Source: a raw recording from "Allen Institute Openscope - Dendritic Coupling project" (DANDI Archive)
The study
The project images awake, head-fixed mice, free to run on a wheel, to ask whether coupling between apical dendrites and cell bodies of cortical pyramidal neurons depends on how well visual input matches predictions. Mice were habituated to Gabor sequences and natural movies, whose patterns were violated in later sessions.

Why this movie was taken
It is one excerpt of many, not chosen for its content. Male mouse 660986 (Rbp4-Cre;Camk2a-tTA;Ai93, 80 days old) expresses GCaMP6f in layer 5 pyramidal neurons (brighter when calcium rises); area PM. Two planes recorded simultaneously: left, nominal 12 um, aimed at apical dendrites; right, nominal 343 um, aimed at cell bodies. Bright cells can ghost at the same spot in the other panel. Recorded at 11.2 Hz, 3 raw frames averaged per frame, 0 to 42.55 s; motion-corrected and denoised by the authors; fixed contrast set separately per panel; scale not recorded. Forward movies: 'flower' 0.7-9.8 s, 'worms' 10.8-19.8 s, 'Touch of Evil' 20.8-29.8 and 30.8-39.8 s, 'flower' 40.8-42.5 s, with 1 s blanks between. Running: 0 cm/s until about 8.5 s, then variable, up to 22 cm/s (2.1 s means), near 0 again at the end.

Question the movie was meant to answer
How does calcium activity in the dendritic and somatic planes vary during familiar forward movies and running?

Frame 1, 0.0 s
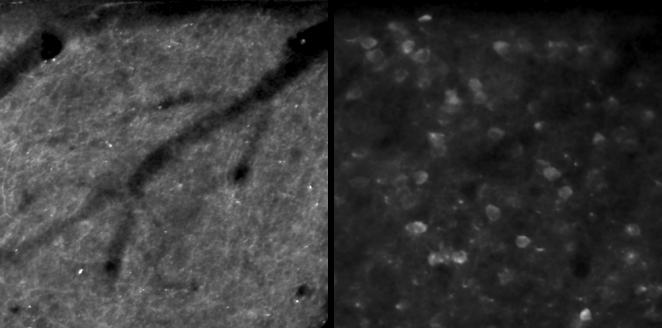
Layer 5 pyramidal neurons in area PM, a higher visual area, span these two planes. Their cell bodies lie deep, and each sends an apical dendrite toward the pia, where its tuft branches through layer 1. In other work, somata are driven largely by input to the basal and proximal dendrites, while tufts collect much of the feedback from higher cortex and thalamus. Somatic spikes can propagate back up the trunk, and tuft calcium spikes can promote bursts at the soma. GCaMP6f reports the resulting calcium, lagging and smoothing the spikes. The experiment asks how the two compartments vary as familiar movies play and the mouse starts to run.

Now the mouse is still and the first movie has not begun. In the superficial plane, labelled processes form a dense mesh with fine fibres and scattered bright puncta, probably dendrites cut in cross-section or varicosities; single tufts cannot be traced to their somata. Blood vessels lack the indicator and so appear as dark branches through it. Deeper, a few dozen somata stand out, many as rings because GCaMP is largely excluded from the nucleus. Their unequal brightness may reflect expression or ongoing firing; only changes over time can separate these.

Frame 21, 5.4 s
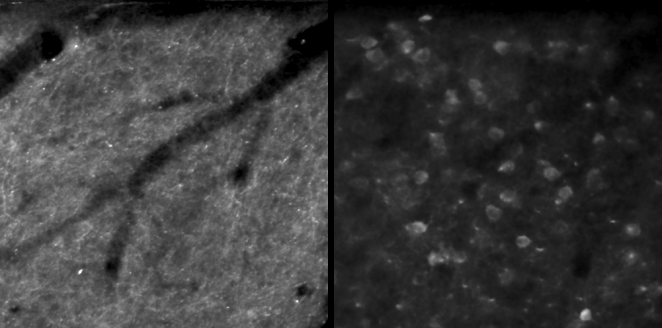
With the mouse still and the flower movie playing since 0.7 s, activity in both compartments is sparse and brief, with no rise shared across the population. In the superficial plane, calcium rises along whole stretches of single dendrites: a forked process beside the large vessel at 1.9 s, gone by 2.7 s, then several long branches near one edge at 3.5 s, largely faded by 4.5 s. The strongest event peaks at 4.8 s, when a forked process at the main vessel's margin and several branched dendrites on one flank light together, then almost vanish by 5.4 s. Such extended signals suggest that spikes spread along the branch, either back-propagating from the soma or generated in the tuft, rather than input at single synapses. Branches lit together may belong to one tuft, although several cells could also fire at once.

In the deep plane, two or three somata brighten briefly at 1.9 s. A few compact spots peak with the tufts at 4.8 s, perhaps trunks of active neurons cut in cross-section, while two central cells peak slightly later, near 5.1 s. One of a lower cluster has dimmed from the start, so some of the initial brightness was activity. A single viewing cannot separate movie-driven from spontaneous firing.

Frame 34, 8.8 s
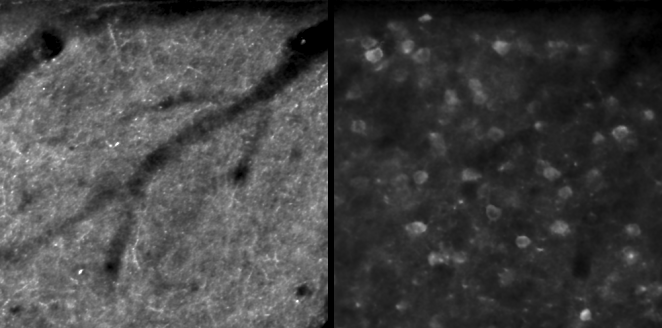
Near the reported start of running, many layer 5 neurons become active almost together, ending a quiet spell in both planes. The two central somata lit at 5.4 s have dimmed by 6.4 s, and few cells change from then until 8.3 s. By 8.8 s, calcium has risen in scattered somata, including one in the upper cluster and several previously faint cells. Long dendritic stretches light up across the superficial plane, including a branched process beside the descending vessel.

The shared timing suggests a common drive. In other work on visual cortex, running brings arousal-related noradrenaline and acetylcholine as well as motor-related input, and these probably contribute here. However, speed is reported only as 2.1 s means, first above zero in the 8.5 to 10.6 s bin, so the first step could fall before or after this rise, and arousal can precede running. The flower movie is also still playing, so an effective scene could recruit these cells. Brain movement in depth could mimic some brightening, but the vessels and steady somata look unchanged, making it unlikely to explain everything. Which compartment rose first cannot be resolved.

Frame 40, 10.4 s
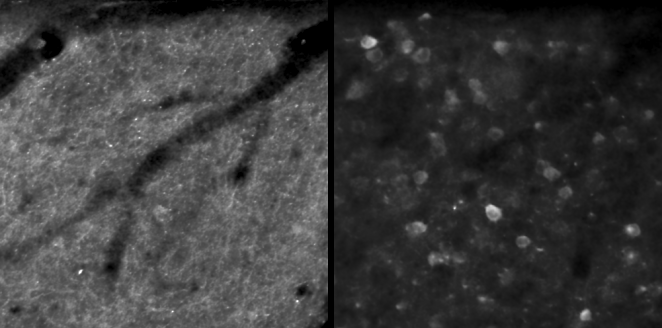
Layer 5 neurons fire in successive small groups rather than in one shared burst, which refines the "almost together" reading at 8.8 s. At 9.1 s the process beside the descending vessel peaks along with two somata, and most of this signal falls by 9.4 s. A different, widely branched set of dendrites around the main vessel is bright at 9.6 s, as a central soma, already rising at 9.4 s, becomes intense. They may belong to one bursting neuron, but shared timing alone cannot show it.

These branches largely fade by 10.2 s while the central soma stays bright. Thin dendrites, with more membrane per volume, generally clear calcium faster, or the soma may have kept spiking. An upper soma brightens by 9.9 s, too close to movie offset to assign a cause. The round bodies in the superficial plane match these two somata, so they are ghosts.

By 10.4 s the tufts are quiet, so the activity after running onset is transient here.

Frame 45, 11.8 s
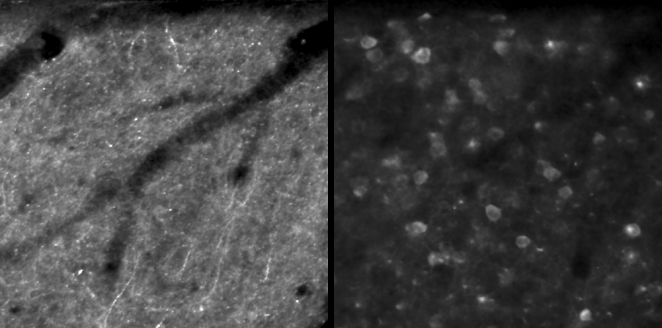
Layer 5 neurons go from a lull into a new wave of sparse activity soon after the worms movie starts at 10.8 s. Until 11.0 s few cells rise, while the intense central and upper somata fade, suggesting that their firing had slowed or stopped and GCaMP6f was reporting calcium clearance. A soma on one flank begins to brighten by 11.2 s. By 11.5 s a ring-shaped cell in the upper cluster and several compact spots have joined it. Some of those spots may be apical trunks of deeper neurons, cut in cross-section.

Superficial dendrites follow: a few branches rise faintly by 11.5 s, and by 11.8 s long stretches are bright at opposite edges of the field and below the descending vessel, so several tufts are probably active. Back-propagation takes only milliseconds, so a lag of some 0.3 s cannot show a spike climbing from soma to tuft; different neurons are more likely being recruited in turn. The delay after movie start suits a visual onset response, although running may contribute or coincide.

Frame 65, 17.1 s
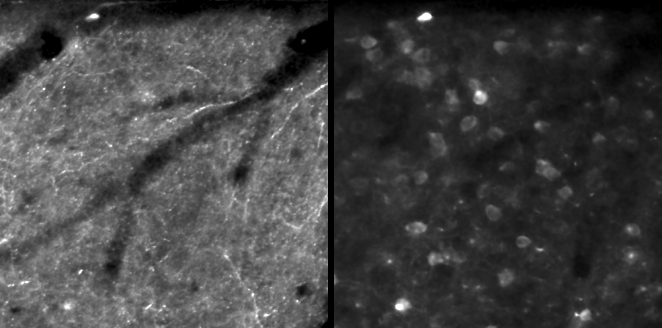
Layer 5 neurons keep firing in small, changing groups throughout the worms movie, with no field-wide rise. The dendritic wave that began by 11.8 s peaks at 12.8 s, 2 s after movie onset, then collapses, leaving the tufts nearly quiet from 13.6 to 14.5 s even though this is the fastest running so far. By 14.7 s a single richly branched tuft lights beside the corner vessel and holds for about a second, and by 15.5 s many shorter branches across the field have joined it. These fade by 16.3 s, and from 16.9 s another set is active along the main vessel and far flank. Changing scenes or running could select these groups, but the lull shows that speed alone does not set tuft activity.

Some somata stay bright longer: an upper-cluster cell is lit by 13.6 s, brightens again by 15.3 s and then fades, while one at the field edge climbs and stays intense through 17.1 s, suggesting repeated firing. Somatic calcium can therefore be high while the visible tufts are quiet, although these cells' own tufts may lie outside the plane.

Compact deep spots are a mixed group. The brightest peaks near 12.0 to 12.3 s, before the tufts, so it need not be their trunk. A bright streak along one soma rises at 14.7 s and fades with the corner tuft, and a small body peaks with the central branches at 15.5 to 15.8 s; these are better candidates for trunks or other dendrites.

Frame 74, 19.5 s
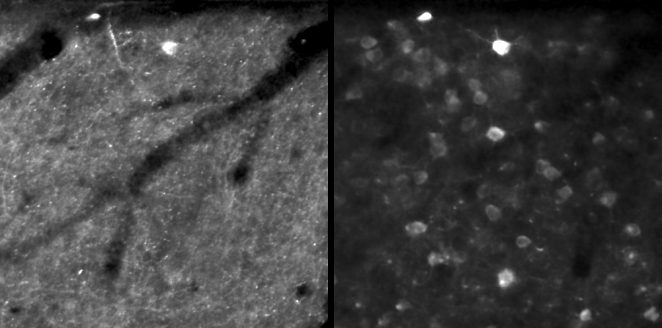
Layer 5 activity falls into a tuft lull, then returns as a strong event concentrated in a few neurons before the worms movie ends. At 17.4 to 17.9 s a ring-shaped soma and a lower-flank soma are intense, the second as flank branches on its side of the field light up, so these could be one neuron. The dendrites along the main vessel and flanks fade by 18.2 s. The edge soma stays intense throughout, so its repeated firing continues while the tufts in view are quiet.

From 18.7 s several cells of the upper cluster brighten. At 19.0 s a previously dim soma near the upper edge becomes intense, with calcium filling several proximal dendrites, probably during a high-frequency burst. A branched superficial dendrite, faint at 18.7 s, jumps at 19.0 s and dims by 19.5 s while the soma stays bright. The same short branch lit with the same soma at 9.1 s, which makes it a good candidate for that cell's tuft; the round superficial counterpart of the soma is a ghost and adds no evidence. Two other somata, one central and one lower, are bright by 19.5 s without matching tuft signals, so the compartments need not look alike.

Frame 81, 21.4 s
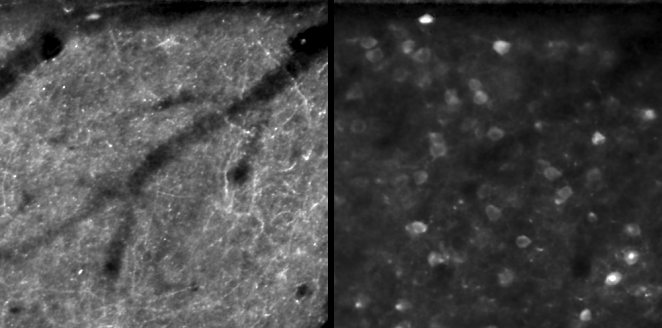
Layer 5 neurons fall quiet through the blank, then form a new active group just after "Touch of Evil" starts at 20.8 s. The intense upper soma loses its lit proximal dendrites by 19.8 s and dims gradually, as do the central and lower somata, consistent with calcium clearing after their bursts. The edge soma, bright since the worms movie, also begins to decay. Some firing continues without a movie: an upper-central soma brightens at 20.1 s, about 0.3 s after the movie ends, and a small soma begins to rise by 20.3 s.

A flank soma is bright by 20.9 s, too close to movie onset to assign a cause. By 21.4 s, three more somata on that flank have brightened, and long dendrites light up mainly above the same side, with fainter ones elsewhere. Because apical trunks run roughly vertically, some may belong to these cells, but none can be matched. The delay resembles that after worms onset, which strengthens the case for a visual onset response. Running could still contribute.

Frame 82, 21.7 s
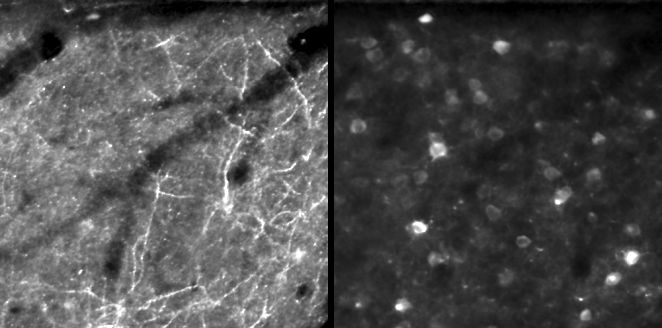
Layer 5 tuft activity now surges about 0.9 s after movie onset, as many dendrites that were faint at 21.4 s become bright over long, branching stretches in only 0.3 s. Calcium fills the process beside the descending vessel, a forked branch nearer the main vessel and several fibres along the lower edge, so the wave extends well beyond the flank. Such continuous filling again favours regenerative spikes, probably in several tufts.

The somata diverge: a central cell, a lower-central cell and one near the lower edge brighten strongly, while three flank cells dim and another stays intense. The first responders are therefore already giving way to a second group. The round superficial glow matching the intense flank soma is probably a ghost, and one may also add to the process's blunt end.

This resembles the worms wave, whereas activity stayed sparse after flower onset in the still mouse, so running or arousal may amplify visual responses.

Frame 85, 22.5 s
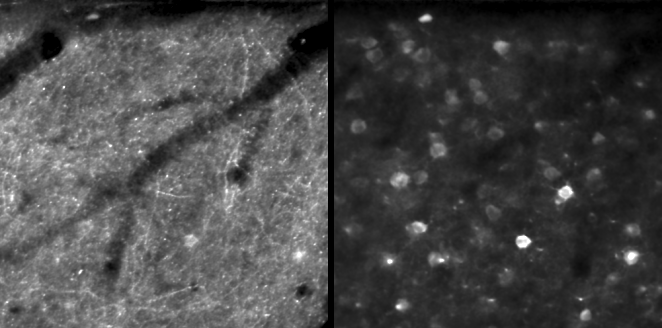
Layer 5 tuft activity peaks and collapses within about 0.6 s while another group of somata takes over. At 21.9 s the forked branch near the main vessel and several lower dendrites brighten further, but fibres toward the flank are already mostly fading by 22.2 s. The process beside the descending vessel and the forked branch last slightly longer, then nearly disappear by 22.5 s. These staggered decays suggest that several tufts stopped spiking at slightly different times. Because the movie is still playing, the surge is transient, as expected if onset responses adapt or its opening scene passes.

The central soma dims alongside the tufts, whereas a previously faint ring-shaped cell fires strongly from 21.9 s and is intense by 22.2 s. Two more somata brighten by 22.5 s, with no new tuft wave. Their tufts may lie outside this plane, or their spikes may invade them weakly. The round superficial body matching the ring-shaped cell is a ghost, so the branch ending beside it is not evidence of a connection.

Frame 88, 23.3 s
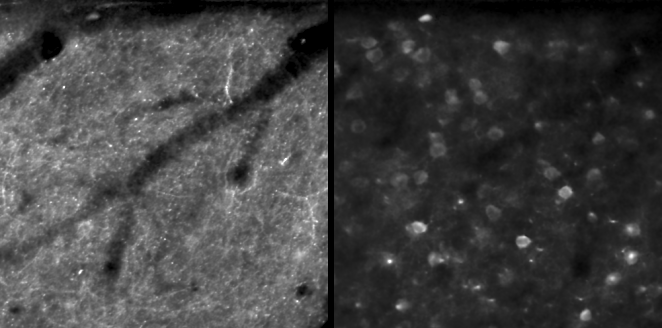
Layer 5 tufts produce a second, smaller wave while most of the recently active somata wind down. The ring-shaped cell that was intense at 22.2 s and its bright central neighbour dim steadily from 22.5 s, and a cell that flared only at 22.5 s is already near baseline by 23.0 s, as expected if their firing has slowed and calcium is clearing.

Over the same interval, a process joining the main vessel's margin, a short flank segment and a branched dendrite on that flank start to brighten by 22.7 s and peak at 23.0 s, along with fibres at the opposite edge. The forked process and flank branches are the very ones that lit together at 4.8 s, and they fired as a set only on those two occasions. A unit that returns whole, 18 s later and under a different movie, is best explained as one neuron's tuft filled by spikes that spread through all its branches. Most of it fades by 23.3 s, but the process at the vessel stays bright a little longer.

A compact deep body below the flank peaks at the same two moments and hardly at any other, so it is probably this neuron's trunk, with the soma below the imaged plane. That would explain tuft activity without a matching soma, with no need for isolated tuft spikes. A lower flank soma brightens only by 23.3 s, with no demonstrable link to these dendrites.

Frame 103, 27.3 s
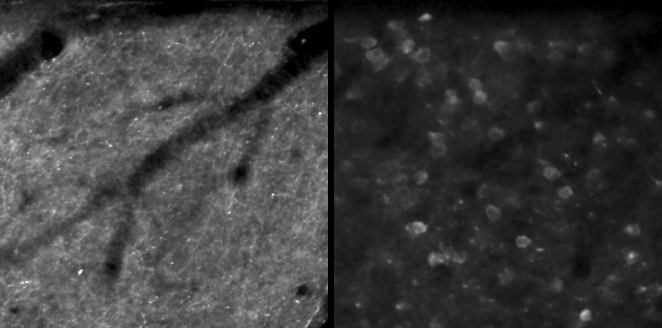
Layer 5 tufts fire in brief successive events mid-movie, then both planes fall quiet. By 24.1 s calcium fills long, branching dendrites above the main vessel and on the opposite flank, and most of it is gone by 24.6 s, when other branches crossing that vessel are rising toward a peak at 24.9 s. These events cover about 4% of the superficial plane, against more than a quarter for the wave after movie onset, so mid-movie tuft activity continues but the onset remains the dominant event.

Somatic signals outlast these events. The edge soma peaks again near 23.8 s and decays over the next second. A lower-flank soma, one of the first onset responders, jumps at 24.6 s, is most intense at 24.9 s and stays bright past 25.4 s, by which time the visible tufts are quiet, probably after repeated spiking. An upper-central soma, the one that fired in the last blank, flares by 26.0 s and has largely dimmed by 26.8 s; round superficial bodies matching these last two are ghosts.

At 26.5 to 26.8 s a forked tuft branch and a thin deep process light together, but are too far apart laterally to assume one neuron. Both fade by 27.3 s, so continued viewing alone does not sustain strong activity.

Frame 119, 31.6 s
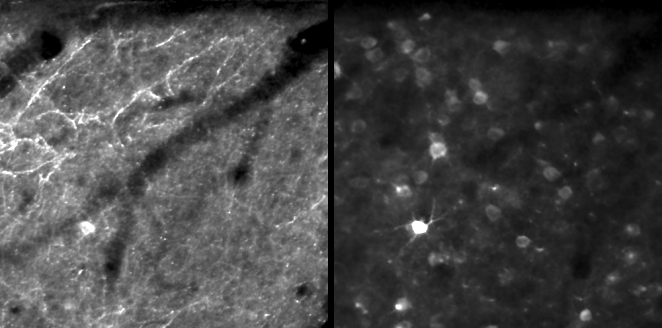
Layer 5 neurons pass from a near-silent spell into a large response in both compartments, beginning about 0.5 s after "Touch of Evil" restarts at 30.8 s. Before that, at 28.1 to 28.4 s, scattered tuft branches light with two compact deep bodies. Several of these branches had lit at 15.5 s, when the larger deep body also rose, so it is probably their trunk or parent cell. Both planes are then quiet from 28.9 to 29.7 s. The mouse has almost stopped (about 1 cm/s from 27.7 to 29.8 s), so low arousal may contribute, although a dull stretch of movie could too. During the blank, the upper-central soma brightens by 30.2 s, again just after movie offset as at 20.1 s, without new tuft branches, since the superficial puncta at its position are probably its ghost. An upper-cluster soma joins it by 30.5 s, too early for the restarted movie to explain.

By 31.3 s long, branching tuft dendrites on one flank and a lower-flank soma rise together, and by 31.6 s both are intense, the soma with its proximal dendrites lit, probably during a burst. The flank tuft is the one that fired at 24.1 s, when this soma did not, so it probably belongs to another cell. A compact deep body peaked with it both times and is the better candidate for its trunk. The latency resembles those at 11.8 and 21.7 s, which supports an onset response. The mouse has also resumed running, so arousal may add gain.

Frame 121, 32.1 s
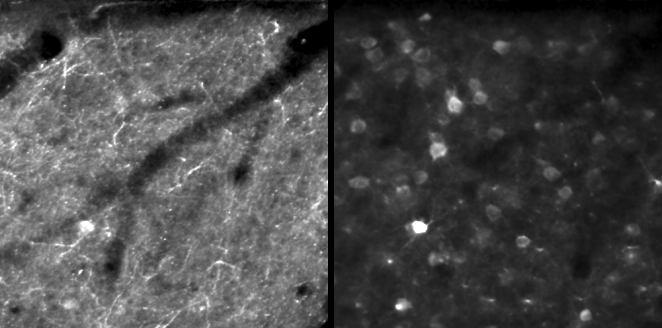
Layer 5 neurons hand the onset response to a new, more scattered group within half a second, while the area of lit tuft keeps growing. The long flank dendrites dim after 31.8 s and have nearly all faded by 32.1 s, as expected if their spikes were brief. Other branches, faint at 31.8 s, take over by 32.1 s: crossing processes beside the corner vessel, a forked branch in the lower field and shorter stretches around the main vessel. A short segment brightens where one of the fading branches seemed to continue, so it is probably part of another dendrite crossing there, although a local event cannot be excluded.

The lower-flank soma stays bright while its proximal dendrites fade, again fitting faster clearance in thin processes; its firing may already have slowed. An upper-central soma, rising at 31.8 s, is bright by 32.1 s, along with two ring-shaped flank cells and a process at the field edge. This turnover resembles that at 21.7 to 22.5 s, and some of the cells are the same: the central soma and this lower-flank soma fire within about a second of both starts of "Touch of Evil". That favours drive by the opening scene. Others, such as the ring-shaped cell that was intense at 22.2 s, respond only once, so recruitment is partly repeatable.

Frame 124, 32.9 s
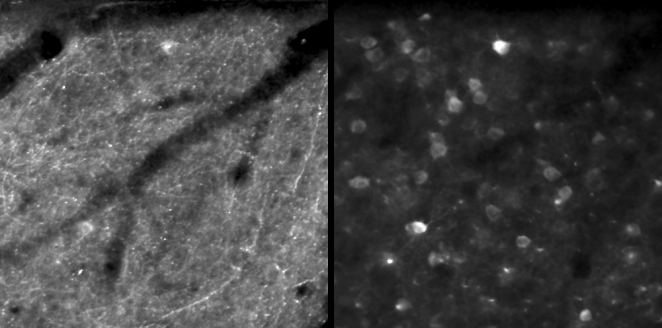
Layer 5 tuft activity reaches the peak of this onset response at 32.4 s, then collapses within one frame as a strong burst in one cell outlasts it. Between 32.1 and 32.4 s an upper-edge soma goes from moderate to intense, its calcium extending into a proximal dendrite, and two flank somata brighten. The short superficial branch that lit with this upper-edge soma at 9.1 and 19.0 s lights with it again. Three joint events make a soma and tuft of one neuron likely, and the branch fades within about half a second while the soma stays bright. The soma's round superficial counterpart is a ghost. The flank pair fades by 32.9 s, probably after only a few spikes.

The crossing dendrites beside the corner vessel, part of the tuft seen at 14.7 s, also peak at 32.4 s and are nearly gone by 32.9 s. Most other tuft branches have already dimmed by 32.6 s. A different set then fills by 32.9 s: long dendrites down the far flank and one along the lower edge, while a compact deep spot brightens too.

This second wave comes 2.1 s after movie onset, close to the smaller wave about 2.2 s into the first showing. The dendrites are different ones, however, so the match is in timing only and coincidence or running could explain it.

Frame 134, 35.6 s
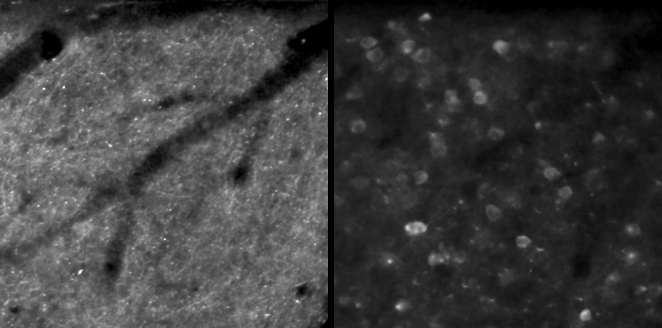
Layer 5 neurons complete one tuft wave, fire another through different dendrites, then quiet in the superficial plane mid-movie. The far-flank and lower-edge branches peak near 33.2 s and largely fade by 33.7 s. A compact deep body beneath a forked flank branch brightens and fades at about the same time. It could belong to that tuft, but they could also overlap by chance, and ghosting may add to the glow at the fork.

By 33.7 s calcium fills branches above the main vessel, beside the descending vessel and at the opposite edge. Several remain bright at 34.3 s, but nearly all have faded by 34.8 s. A soma on the lower flank flares with them, peaking near 34.3 s and then dimming slowly as the upper-edge soma also declines. It touches the lower-flank soma that burst at 31.6 s but is a separate neighbour, last strongly active at 17.7 s. The flank branches lit with it then light again now, so they are candidates for its tuft.

This wave, about 3 to 3.5 s after movie onset, resembles in timing the one at 3.3 s in the first showing. The active soma and most of the branches differ, however, so it adds little to the case for scene-locked drive.

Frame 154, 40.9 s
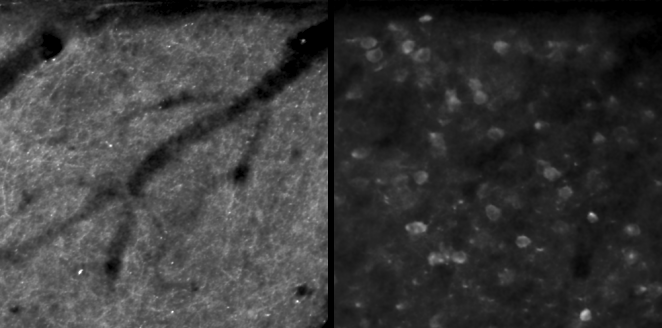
Layer 5 neurons break the mid-movie quiet with late tuft events and bursts in different cells, then fall back toward baseline across the blank. Activity is low at 36.4 s. By 37.5 s, calcium fills branches above the main vessel and one central soma, rising since 36.9 s, is intense; the round spot on that vessel is its ghost. By 38.3 s those branches have faded, dendrites on the flank below the corner vessel are lit, and the soma that peaked at 34.3 s is intense again. This is its third joint event with some of those flank branches, after 17.7 and 34.0 s, so they probably form part of its tuft. Two upper-central somata peak at 38.8 and 39.1 s, alongside a short deep process and a few superficial branches at nearly the same position, where ghosting may contribute.

The last second or so of the first showing was almost silent, so scene content alone cannot set these responses. Yet the mouse is slow at the end of both showings, so speed does not explain the difference either.

An edge soma and a lower one jump at 39.6 s, just before the movie ends, and are still bright in the blank at 40.1 s with the tufts quiet, so their signal there is mainly decaying calcium. A smaller lower cell does rise after the offset. By 40.9 s most have dimmed; flower, restarted at 40.8 s, is too recent to judge.

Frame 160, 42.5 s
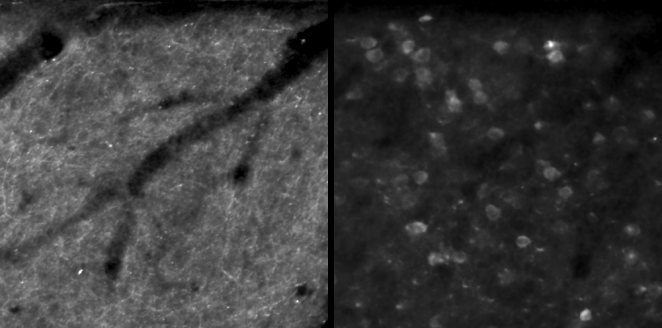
Layer 5 neurons fire one after another soon after flower restarts at 40.8 s. By 41.2 s, an upper-flank soma and its proximal dendrite are rising, as are a long tuft dendrite at the opposite edge and a process below the descending vessel. The soma is intense by 41.5 s, probably from a burst. The edge dendrite fades by 41.7 s, while a forked branch and lower-edge dendrites peak at 42.0 s and are almost gone by 42.5 s. An upper-cluster soma peaks at 42.0 s, a neighbour at 42.3 s, and a compact body beside the first soma stays bright to the end. Ghosts contribute to the superficial glow matching that pair.

The timing is compatible with an onset response that does not need fast running, but it is a weak one: lit dendrites cover about 1% of the plane, against 20 to 28% after the two starts of "Touch of Evil" in the running mouse, and resemble the small response to flower at 0.7 s, also at rest. This leaves room for running or arousal to amplify onset responses, or for flower to drive these cells less. Across the excerpt, tuft events are brief and somatic signals often longer. A few somata and compact deep bodies fired repeatedly with the same branches, but most cells remain unmatched, so coupling cannot be measured.

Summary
Layer 5 pyramidal neurons work here as a sparse, changing population: small groups of somata and long stretches of tuft dendrite become active in turn, without a field-wide burst. In the still mouse, activity was brief and scattered, strongest at 4.8 s. Many cells became active at 8.8 s, near running onset, but the tufts were quiet by 10.4 s. Tuft waves followed the later movie starts. After worms and both showings of "Touch of Evil" they were large, starting within 0.5 to 1 s and peaking at 12.8, 21.9 and 32.4 s; after the second flower start the response was small (42.0 s). Others arose mid-movie, as at 15.5, 24.1, 34.0 and 37.5 s, separated by lulls (13.6–14.5, 28.9–29.7, 36.4 s).

Calcium filled whole branches and usually left within a second, as expected of spikes spreading along thin dendrites, whether back-propagated or generated in the tuft. Some somata stayed bright for longer, one at the field edge from about 15 to 20 s, probably from bursts and slower calcium clearance. At the last frame both planes were mostly near baseline, except for a few cells, so the changes were reversible.

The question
Partly answered. Both compartments vary sparsely and transiently during familiar movies. Tuft signals come in brief waves, largest after movie onset, whereas individual somata often outlast them. In another recording of this mouse, running throughout, all five movie starts, flower included, were followed by clear tuft waves; clips from two other mice showed little or none. When "Touch of Evil" was repeated here, the pattern of active cells best matched the first showing at the same moment of the movie, and somatic patterns repeated similarly in three other recordings. Some of the drive is therefore scene-locked, but many cells responded only once.

Running is not resolved. Lit tuft area was about ten times lower in the still mouse (0–8.5 s) than while running, and a quiet spell fell when the mouse almost stopped (27.7–29.8 s). However, a lull also occurred at the fastest running (13.6–14.5 s), and within the running period the relation to speed was weak. Speed is known only as 2.1 s means and overlaps movie content. A few tufts gained likely partners, but too few to measure coupling.

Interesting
1. Some superficial branches returned as a fixed set with the same deep partner. An upper-edge soma fired with one short branched dendrite at 9.1, 19.0 and 32.4 s, and a lower-flank soma with flank branches at 17.7, 34.0 and 38.3 s. Three compact deep bodies each peaked with their own branch set twice (4.8 and 23.0; 15.5 and 28.4; 24.1 and 31.6 s), probably as trunks or parent cells, so tuft events without a visible soma may have unseen ones. This agrees with work in V1, where nearly all tuft events had a somatic counterpart while about 40% of somatic events failed to reach the tuft (PMC6974354). Confidence is moderate; tracing in a volume with sparse labelling would test it.

2. Somata can fire in blanks while visible tufts stay quiet. The same upper-central soma rose about 0.3 to 0.4 s after movie offset at 20.1 and 30.2 s, but not after the other two offsets. It could be an offset response, spontaneous or movement-related firing. Longer blanks would test this.

3. Two touching lower-flank somata behave differently. One fired after both "Touch of Evil" starts (21.7, 31.3 s), the second time with lit proximal dendrites; its neighbour fired at 17.7, 34.0 and 38.3 s. The first may be tuned to the opening scene; with two showings this is suggestive only. Many shuffled repeats, with running tracked, would test tuning; targeted electrical recording would test bursting.

